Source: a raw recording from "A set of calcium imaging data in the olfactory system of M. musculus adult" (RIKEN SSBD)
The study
The authors use in vivo two-photon GCaMP imaging (Olympus FV1000) in adult mice to record sensory neuron cell bodies, their axon terminals in olfactory bulb glomeruli, and mitral/tufted cells, comparing activity during nasal airflow and during odours at several dilutions.

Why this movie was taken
It is one of many airflow recordings, repeated at several rates (50, 100, 200 and 300 among those listed). This is rate 300 (probably mL/min), field posterior2, trial 2. It shows olfactory sensory neuron axon terminals in glomeruli; the GCaMP variant is not recorded. Both panels show the same 509 x 509 µm field, 1.99 µm per pixel. Left: fluorescence (gray), lightly smoothed. Right: dF/F against the mean of 0-9 s, blurred by 4 µm; black no change, red to yellow to white increases (+12, +32, +60% or more), blue to cyan decreases (-10, -20%). There are 104 frames, 0.429 s apart (3-frame running mean), covering 0-44.2 s. Airflow times are not recorded; onset near 13 s is only inferred from other trials, and the end is unknown. Motion and bleaching are uncorrected. Sniffs cannot be resolved; fast flicker or banding may be aliasing.

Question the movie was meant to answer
Does calcium in the sensory axon terminals change in relation to nasal airflow, and if so where and when?

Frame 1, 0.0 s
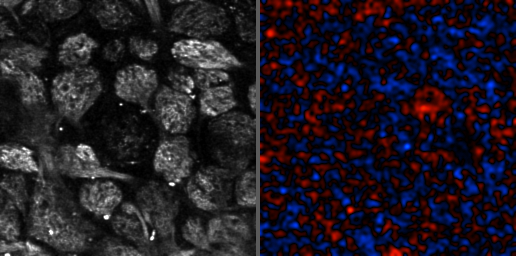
Each rounded patch is a glomerulus, a knot of neuropil where the axons of olfactory sensory neurons end. In mice generally, neurons expressing the same odorant receptor converge on one or a few glomeruli per bulb, so neighbouring patches here probably report different receptors. Tapered bundles entering some of them are most likely axons arriving from the nerve layer. The dark gaps hold unlabelled periglomerular cells, dendrites and vessels.

When a sensory neuron fires, calcium enters its terminals through voltage-gated channels, GCaMP brightens and glutamate is released onto mitral and tufted cells. Odours start this through receptor, cAMP and cation-channel signalling in the cilia. Many sensory neurons are also reported to respond to mechanical pressure through the same cascade, so airflow alone could drive some glomeruli, although trace odour in the air could do so too.

The terminals are now at rest. Resting GCaMP brightness differs among glomeruli, which reflects expression and axon density as much as calcium. Most of the map is fine-grained noise, but one glomerulus right of the field's centre sits coherently above its own baseline mean, and its glomerulus-shaped outline suggests a spontaneous or breathing-linked calcium fluctuation shared by its axons.

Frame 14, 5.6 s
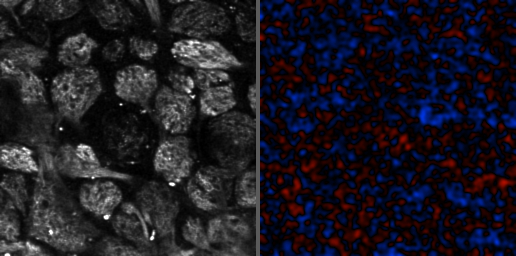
The sensory axons in the glomerulus just right of centre are losing calcium, while the rest of the map stays at rest. Their signal starts above its baseline mean, fades over the first 2 s or so, and is modestly below that mean by about 4.7-5.6 s. This looks like recovery from activity before or at the start of recording: firing eases, pumps and exchangers clear calcium from the terminals, and GCaMP slowly releases what it bound. The negative value need not mean inhibition, because the baseline average includes the elevated start.

A drift lasting seconds is slower than single breaths, typically a few per second in mice, so it weakens the breathing-linked reading, although aliasing of that rhythm or a small focus shift remains possible. The other glomeruli show only brief, patchy or banded flicker, and their resting brightness and outlines hold steady. No shared response has begun, as expected before the inferred airflow onset.

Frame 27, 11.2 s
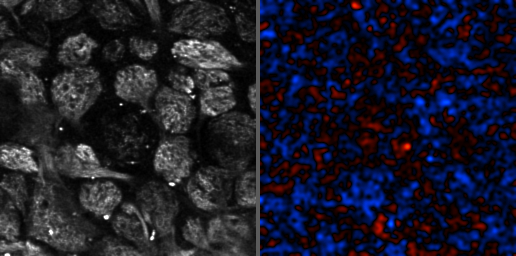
The sensory axon terminals remain at rest, with no coordinated calcium rise before the inferred airflow onset. The glomerulus just right of centre is still partly low at 6.4 s, is close to its baseline mean by 7.3-8.6 s, and then shows only mixed flicker. Its early dip was therefore brief rather than a lasting suppression, although a small focus change could still explain it.

By 9.4-11.2 s the recording is past the baseline window, yet most glomeruli stay near zero, so resting calcium is roughly steady and bleaching is slight. Probably, low spontaneous firing lets in about as much calcium as the terminals extrude. The dim central glomerulus reads slightly high at 10.3 s, but its low baseline magnifies noise. One glomerulus below it reads weakly low at 11.2 s, too briefly to call a response. Paired rises and falls beside the curved axon bundle suggest slight tissue movement rather than calcium entry.

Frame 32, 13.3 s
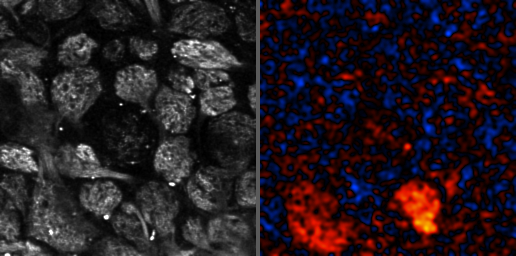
The sensory axons of two dim glomeruli are now loading with calcium, the first clear response and close to the inferred airflow onset. GCaMP is at baseline in both through 12.9 s. By 13.3 s it has risen, averaged over each glomerulus, about 7% in the large wedge-shaped one and 15% in the one beside the curved axon bundle. The running mean blurs the step, so the true rise is probably steeper.

Each signal fills its own glomerulus while outlines hold still, favouring calcium entry over tissue movement. The simultaneous start suggests a shared stimulus reaching two receptor populations, probably by driving spikes that open terminal calcium channels. Airflow could act mechanically or carry trace odour; this frame cannot separate them.

The round glomerulus between them does not join; its weak dip, still about -4% at 11.6 s, partly fades by 12.9 s. The glomerulus right of centre dips to about -4% at 11.6-12.4 s, so its resting calcium wanders before any shared response. Glomeruli farther up also remain near baseline, but line-by-line scanning could make an abrupt response appear first in the lower field, so selectivity is provisional.

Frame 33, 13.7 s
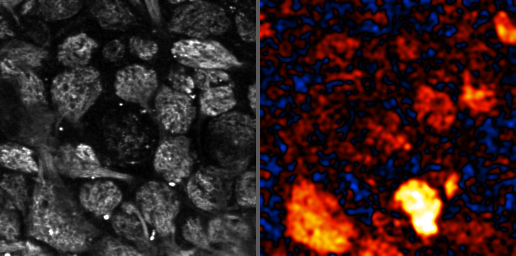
The sensory axons in the first two glomeruli carry more calcium, while terminals in several others join them. The dim glomerulus beside the curved axon bundle climbs from about 15% to 50%, passing 60% in its lower part, and visibly brightens in raw fluorescence; the wedge-shaped one reaches about 20%. Continued spiking, with calcium entry outpacing extrusion, would explain the climb, but the three-frame mean can turn one abrupt step into a similar ramp.

Newly raised are a glomerulus at the upper right edge (about 20%), parts of the right-hand cluster (7-15%), and one at the lower edge (13%). The apparent delay in the upper field fits scan order and frame averaging, so it need not be a biological latency. Selectivity now looks firmer: the round glomerulus between the two strongest responders stays flat, and another lies quiet directly below a responder. Graded recruitment suggests that receptor populations differ in sensitivity to the stimulus, whether pressure or trace odour. The dim central glomerulus rises only about 6% and patchily, so its response remains uncertain.

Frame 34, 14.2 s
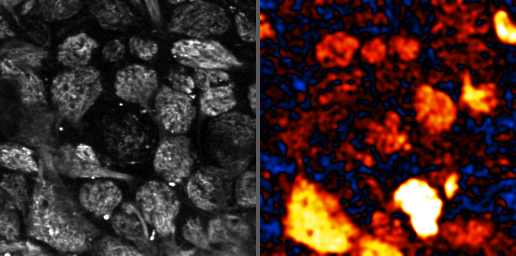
The sensory axons of more glomeruli are now taking up calcium, so one shared stimulus is reaching many receptor populations with graded strength. A row of three glomeruli in the upper field, at 3-6% at 13.7 s, now fills out to roughly 10-12%, and one at the lower right rises similarly. Earlier responders climb further: the wedge-shaped glomerulus reaches about 35%, the one at the upper right edge averages 45-50% and passes 60% in places, and the strongest goes wholly beyond the 60% display limit. The glomerulus just right of centre and its right-hand neighbour reach about 17% and 28%. The dim central glomerulus now looks like a real but uneven responder, strongest in its lower right part, although its low baseline still inflates the ratio.

Selectivity holds, because several bright, well-filled glomeruli beside responders have barely changed: the spindle-shaped one and the round one below the row are up by only about 2-4%, and the round one between the strongest responders is flat. Receptor-specific sensitivity probably explains this.

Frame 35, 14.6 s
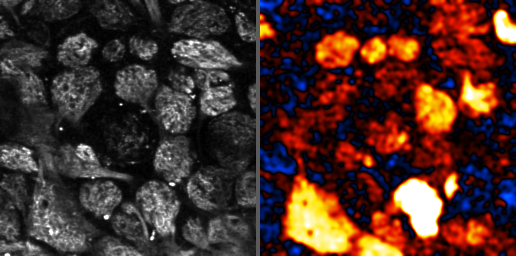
Calcium is still building in the sensory terminals, and the later-joining upper row has about doubled its rise. Its three glomeruli go from about 10-12% to 19-25%, and the glomerulus just right of centre from 17% to 27%. Its right-hand neighbour averages about 40% and reaches 60% in places, including near the base of a tapered extension that may be incoming axons. The strongest responder and the one at the upper right edge still climb beyond the display limit, as raw fluorescence shows, so calcium entry there goes on exceeding extrusion. The wedge-shaped glomerulus gains only slightly, to about 41%, so entry and extrusion may be approaching balance there. Gains in a fourth frame hint at continued loading beyond a smoothed step, whereas the upper row's rise could still be one abrupt step.

The spindle-shaped glomerulus and the large one above it now show a weak, patchy rise of roughly 7-10%, and the large round one left of centre about 6%. These axons are probably less sensitive to the shared stimulus. Selectivity remains: the round glomerulus between the strongest responders is still near baseline, and the dim one at the right edge is near or slightly below it.

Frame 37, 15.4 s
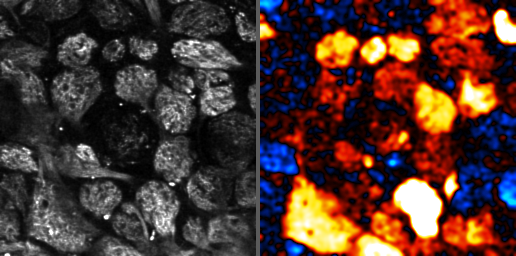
The sensory axon populations are now diverging: calcium keeps building in some glomeruli while signal falls below baseline in others. The upper row climbs from about 19-25% to roughly 28% in its left member and 42-45% in the right two. Its rise now spans more frames than the three-frame mean can smear from one step, supporting continued loading, although slow GCaMP kinetics could add to it. The wedge-shaped glomerulus stays near 41-43%, so calcium entry and extrusion there are probably near balance. The dim central glomerulus weakens except at its lower right.

The round glomerulus below the row now rises about 9% throughout, and the large round one left of centre about 7%, so weak responders are still being recruited.

Signal falls progressively in the bright glomerulus at the left edge (about -8%) and the one at the lower-right edge (about -13%), with a weaker dip of about -3% beside the latter; small glomeruli at two left corners of the field fall similarly. Dips confined to whole glomeruli argue against uniform bleaching, though a local focus shift remains possible. These axons may be losing tonic firing, perhaps because airflow clears ambient odour; presynaptic inhibition by bulb interneurons is another possibility.

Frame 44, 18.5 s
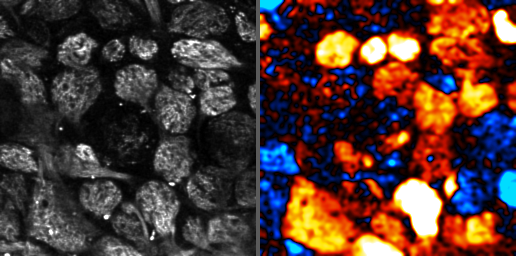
The sensory axon populations now follow different time courses under what is probably one continuing stimulus. Calcium slips back by about a third in the glomerulus just right of centre (34% to 23%), its right-hand neighbour (47% to 33%) and the wedge-shaped one (41% to 27%), so extrusion there exceeds entry. The strongest responder, though off the map's scale, also begins to dim in raw fluorescence, from roughly 140% to 120%. Meanwhile the right two of the upper row climb to about 70%, and the spindle-shaped glomerulus, the large one above it and the round one below the row creep up to 12-16%. Simultaneous rises and falls argue against stimulus end or bleaching as the common cause. Receptor-cascade adaptation or presynaptic inhibition probably pulls some populations down while others remain driven.

The round glomerulus between the strongest responders fills briefly to about 8% at 16.3-16.7 s and falls back to 3%, so its axons respond weakly and transiently.

Suppression deepens: the lower-right edge glomerulus passes the map's -20% limit, and a small one above the right-of-centre responder reaches about -9%. This fits calcium clearing after lost tonic firing; the lower-right edge one dips alike in other trials of this field, which makes focus drift an unlikely main cause.

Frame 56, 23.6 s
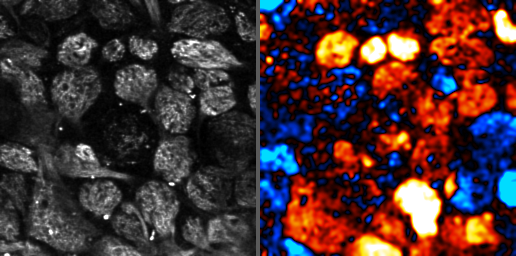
The sensory axon populations keep diverging, and calcium now drains steadily from most early responders. From 18.5 to 23.6 s the wedge-shaped glomerulus falls from about 27% to 13%, the one right of centre from 23% to 14%, and its right-hand neighbour from 33% to 15%. The strongest responder, off the map's scale, follows in raw fluorescence, from roughly 120% to 85%. The decline is spread over the whole 5 s, steepening slightly after 23.2 s, and is slower than GCaMP would usually fade after firing stopped, so spiking or calcium entry per spike is probably tapering. The right two of the upper row ease only slightly, from about 70% to 60-65%, which argues against the stimulus simply ending during most of this stretch. Adaptation in the cilia, differing among receptor types, fits best; presynaptic inhibition remains possible.

Suppression persists and spreads: the large dim glomerulus near the right edge becomes more evenly negative, about -8%, while the lower-right edge one deepens beyond the map's limit to nearly -30%. Lasting loss of tonic firing fits this, although slow focus drift or bleaching could add to it.

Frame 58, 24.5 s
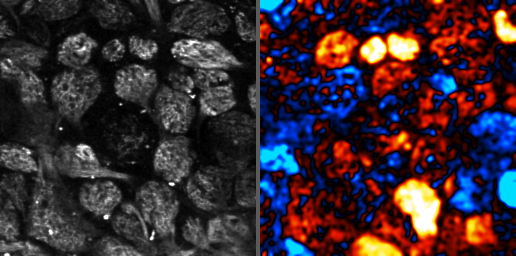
The sensory axons of nearly all active glomeruli now lose calcium together, so the drive they share is probably ending or dropping sharply. The fall is under way at 24.0 s and larger by 24.5 s. The left glomerulus of the upper row drops from about 30% to 19%, the wedge-shaped one and the right-hand cluster break into patchy signal near 3-6%, and the strongest responder falls from roughly 85% to 60%, coming partly back on scale. Even the slow climbers, the spindle-shaped glomerulus and the large one above it, halve to roughly 5%. The right two of the upper row give way least, staying near 53-61%.

This shared, faster decline differs from the earlier glomerulus-by-glomerulus tapering and is hard to explain by adaptation alone. With less spiking, extrusion outpaces calcium entry while GCaMP releases bound calcium.

A focus shift could also dim the field, and the large round glomerulus left of centre turns slightly negative. However, the suppressed glomeruli do not deepen consistently, and the same joint fall occurs within about half a second of this time in the other trials at this airflow rate, which points to the end of the stimulus. The suppressed glomeruli show no clear rebound yet.

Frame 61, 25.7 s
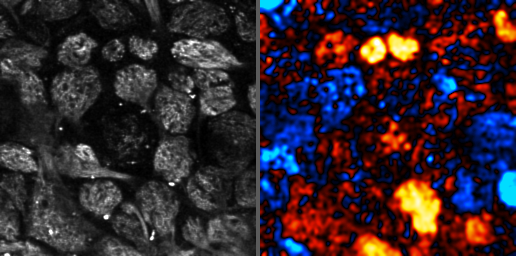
The sensory axon terminals keep clearing calcium after the shared drive fell, on average more slowly than in the drop up to 24.5 s. The strongest responder is now fully on scale, easing from about 60% to 40%, the left member of the upper row goes from 19% to 10%, and the round one below the row fades almost to baseline. The right two of the upper row, which gave way least before, now fall clearly too, from about 53-61% to just over 40%. Extrusion probably still outpaces entry, with slow GCaMP unbinding adding to the tail. Residual spiking could also help hold up the strongest glomeruli.

The large round glomerulus left of centre, which turned slightly negative at 24.5 s, is now coherently low at about -6%. The same glomerulus dips just after the shared drop in other trials at this rate, so a pause in tonic firing or lingering inhibition is likelier than focus drift or bleaching. Elsewhere suppression starts to ease: the left-edge glomerulus rises from about -17% to -12%, and the lower-right edge one, still beyond the map's -20% limit, lightens slightly in raw fluorescence. Recovery from suppression is therefore beginning, more slowly than the responders' decline.

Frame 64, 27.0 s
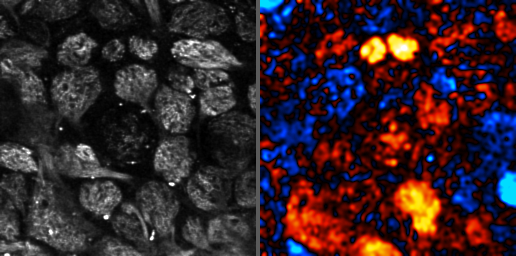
The sensory axons are no longer all clearing calcium together: two early responders reload while others keep fading. From 25.7 to 27.0 s, the glomerulus just right of centre climbs from near baseline to about 11%, and the wedge-shaped one edges from about 7% to 10%. Meanwhile the glomerulus at the upper right edge falls from about 22% to 9%, a responder at the lower right from 16% to 8%, and the strongest responder from 39% to 28%. The right two of the upper row hold near 40%.

Both reloading populations had tapered earlier, so recovery from adaptation, or release from presynaptic inhibition, is possible, under either weak remaining drive or returning tonic firing. Chance spontaneous firing is less likely, because the same two glomeruli turn upward after the shared drop in other trials at this airflow rate.

Suppression lifts in places: the left-edge glomerulus recovers from about -12% to -4%, and the round one left of centre eases slightly, perhaps as tonic firing returns. The lower-right edge one stays below -20%. Opposite changes disfavour a uniform focus shift, though local drift remains possible. The fall at 24.5 s therefore starts a sequence of recoveries rather than a simple return to rest.

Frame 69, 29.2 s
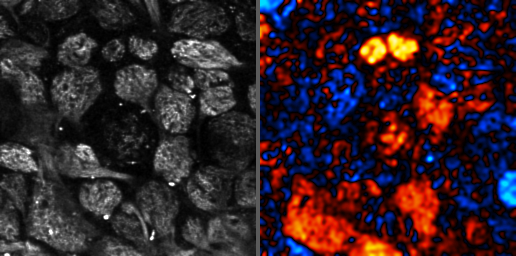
The sensory axons of the strongest responder, beside the curved axon bundle, keep clearing calcium, while two weaker populations hold or extend their recovery. From 27.0 to 29.2 s the strongest one falls steadily from about 28% to 15%. Over the same time the glomerulus just right of centre edges up from 11% to 14%, and the wedge-shaped one fills more evenly at about 12%. Because these recoveries last more than 2 s, a single breath is an unlikely cause; renewed firing, or slow release from adaptation or inhibition, fits better.

The right two of the upper row ease from about 37-43% to 32-33% while their left neighbour fades almost to baseline. This is a slow decay rather than a plateau, yet a third of full signal some 5 s after the shared drop is hard to explain by GCaMP unbinding alone when neighbours clear faster, so those axons probably still fire.

Suppression eases in the left-edge glomerulus, now at baseline, in the large dim one near the right edge, and in the lower-right edge one, from about -23% to -16%, perhaps as tonic firing returns. The round one left of centre stays near -4%, so recovery is uneven.

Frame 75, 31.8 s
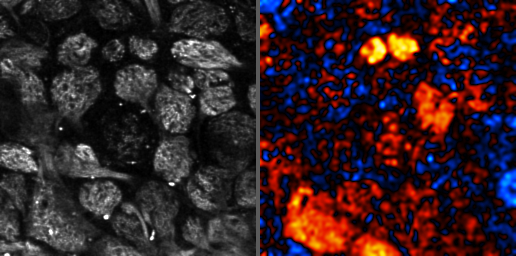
The sensory axons of the strongest responder are nearly back to resting calcium, while the wedge-shaped glomerulus keeps reloading. Beside the curved axon bundle, GCaMP falls from about 15% to a patchy 5%, so extrusion still exceeds entry there. Over the same 2.6 s the wedge-shaped glomerulus rises from about 12% to 15%, and the glomerulus just right of centre from 14% to 16%. The right two of the upper row (about 30%) and the bottom-edge glomerulus (about 25%) also persist, probably because their axons still fire. Peak size therefore does not predict persistence, which suggests that receptor populations differ in adaptation or residual drive.

Suppression is lifting in more populations. The round glomerulus left of centre returns from about -4% to mixed flicker near baseline, which disfavours bleaching and fits returning tonic firing, although reversible focus drift remains possible. The left-edge glomerulus turns weakly positive, and the lower-right edge one eases from about -16% to -10% but stays clearly low. The large dim one near the right edge remains patchily negative, so its recovery is incomplete.

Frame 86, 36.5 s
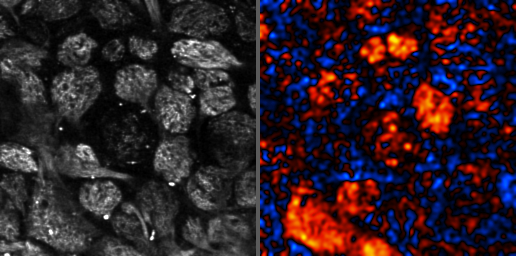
The sensory axons of the round glomerulus between the two early strongest responders now load more fully with calcium, after only a brief, weak rise early in the main response. GCaMP there builds from a patchy 5% at 31.8 s to 8-9% across the glomerulus by 33.5-34.8 s, then holds near 7%. A slow return in these axons, long after the shared drop, could reflect tonic firing recovering or presynaptic inhibition lifting. A similar late rise in two other trials at this rate makes purely spontaneous firing less likely. A persistent dip along the tissue just above hints at slight movement or focus drift, which may add to the rise.

The right two of the upper row now fade together, each from about 30% to 15%, so their sustained firing is probably tapering. The strongest responder is back near baseline. The wedge-shaped glomerulus eases from about 15% to 11%, the one right of centre holds at 16-19%, and the bottom-edge one stays above 20%, so activity persists in some populations while ending in others. The lower-right edge glomerulus eases to about -7%, continuing its slow recovery.

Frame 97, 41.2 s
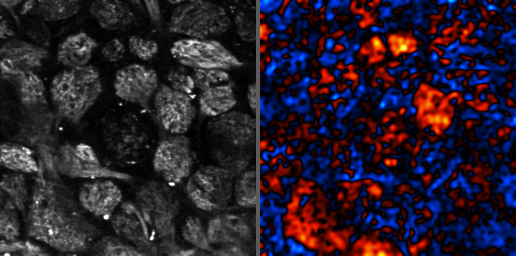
The sensory axons of the two late-active lower glomeruli are clearing calcium again, while three other populations stay loaded. The wedge-shaped glomerulus holds near 10% until about 38.6 s, then slips to a patchier 5%. The round one beside it fades from about 7% to 2%, with scattered signal mainly along its upper rim. The dip just above that rim persists while the interior fades, so displacement alone does not explain the interior rise, although it may explain the remaining rim. The late loading was therefore probably a slow bout of firing, with extrusion now exceeding entry.

The glomerulus just right of centre eases only from about 16% to 13%, the bottom-edge one remains raised at about 15%, and the right member of the upper row holds near 16% as its left neighbour eases slightly. These axons probably keep firing, by residual drive or spontaneously. The lower-right edge glomerulus loses its compact dip and, at about -5%, nears baseline, consistent with returning tonic firing. Weak, scattered negatives elsewhere could reflect drift or bleaching.

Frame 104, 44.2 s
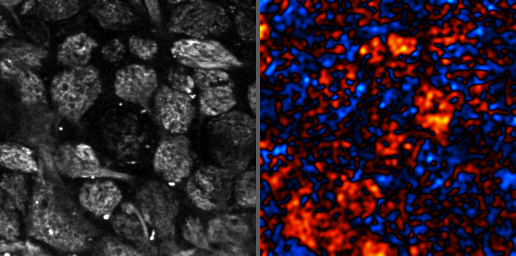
The sensory axons of the round glomerulus between the two early strongest responders gain calcium a second time. GCaMP there is near baseline at 42.0 s, spreads through the interior from 43.3 s and reaches about 6% by 44.2 s, little above its own resting swings of a few percent. The neighbouring wedge-shaped glomerulus also fills out slightly, from 5% to 7%, so 41.2 s may have been a lull rather than the end of their late activity. As the interior rises, the dip above its rim shrinks, which disfavours displacement as the cause. Slow, recurrent firing is possible, though a slight focus shift could contribute because weak negatives ease elsewhere too.

The right-of-centre glomerulus becomes patchier at about 12%, and the upper-row pair eases slightly to 9-14%, so firing there is probably tapering. The dim central glomerulus gains weakly at its lower right.

Terminal calcium therefore changed sharply and selectively near the inferred airflow onset, but several populations end 7-15% above baseline. Because the wedge-shaped and right-of-centre glomeruli reload at the same stage in other trials at this rate, their late activity is probably a sequel to the stimulus; this last small rise could still be spontaneous.

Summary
Each glomerulus gathers sensory axons that, in mice generally, express one odorant receptor. Spikes admit calcium into their terminals, GCaMP brightens, and glutamate release is expected to follow. Until 12.9 s the terminals were mostly at rest, apart from slow swings of a few percent just right of centre. At 13.3 s two lower glomeruli began loading calcium. By 13.7-15.4 s many others had joined at graded strengths, while a few fell below baseline. From 15.4 to 23.6 s the populations diverged: the wedge-shaped, right-hand and strongest responders tapered, the right two of the upper row stayed above 60%, and suppression deepened at the right and left edges. Nearly all active glomeruli lost calcium together around 24 s, probably as shared drive ended. Clearance was uneven: the strongest responder neared baseline by about 32-36 s, whereas the upper-row pair decayed slowly. Suppression mostly lifted, and several glomeruli reloaded late, leaving some 7-15% above baseline at 44.2 s.

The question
The movie, with repeat trials, answers it largely yes. Terminal calcium changes abruptly and selectively near the inferred airflow onset: flat at 12.9 s, rising at 13.3-13.7 s and widespread by 15.4 s. The largest rises are beside the curved axon bundle (roughly 140%), at the upper right and bottom edges and in the upper row. Others rise weakly, rise only briefly, or fall by about 8% to nearly 30% (23.6 s). Three other trials at this rate repeat the onset, the joint fall near 24 s and the suppression, so the response follows a fixed schedule and the fall probably marks airflow ending. In single trials at rates 100 and 50 the strongest peaks are about as large, but most responders decay sooner, so flow rate seems to set persistence more than peak. Airflow responses in about half of glomeruli are reported from earlier work (PMC13116878). Without recorded timing, a no-flow control or breathing data, airflow cannot be proved as the cause, nor pressure separated from trace odour.

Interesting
1. Glomeruli sharing an apparent onset decay differently. At 29.2 s the right two of the upper row remain near 32% while their left neighbour is almost at baseline. Receptor-specific adaptation or lasting drive could explain this (moderately sure). Vary flow duration with filtered air, and compare nostril-blocked or Cnga2-deficient mice.

2. Some glomeruli dip during the response and recover slowly, notably at the lower right edge. The dip recurs in every trial compared, at all three rates, so drift is unlikely to be its main cause; lost tonic firing or presynaptic inhibition could be (the dip is sure, the cause unsure). The left-edge glomerulus also dips, then rebounds above 30% after the stimulus at rates 50 and 100 but only slightly at 300. Block GABA-B and D2 receptors locally, and image the cell bodies.

3. The wedge-shaped and right-of-centre glomeruli reload after the shared drop, in this and other trials at this rate. The round glomerulus between the two early strongest responders rises briefly to about 8% near 16.5 s, then again at 33-36 s. This suggests rebound from adaptation or lifted inhibition rather than spontaneous firing (moderately sure for the first two, low confidence for the third, which is small and not equal in all trials). Make long no-flow recordings with respiration, and vary flow duration to see whether the reloading follows flow offset.

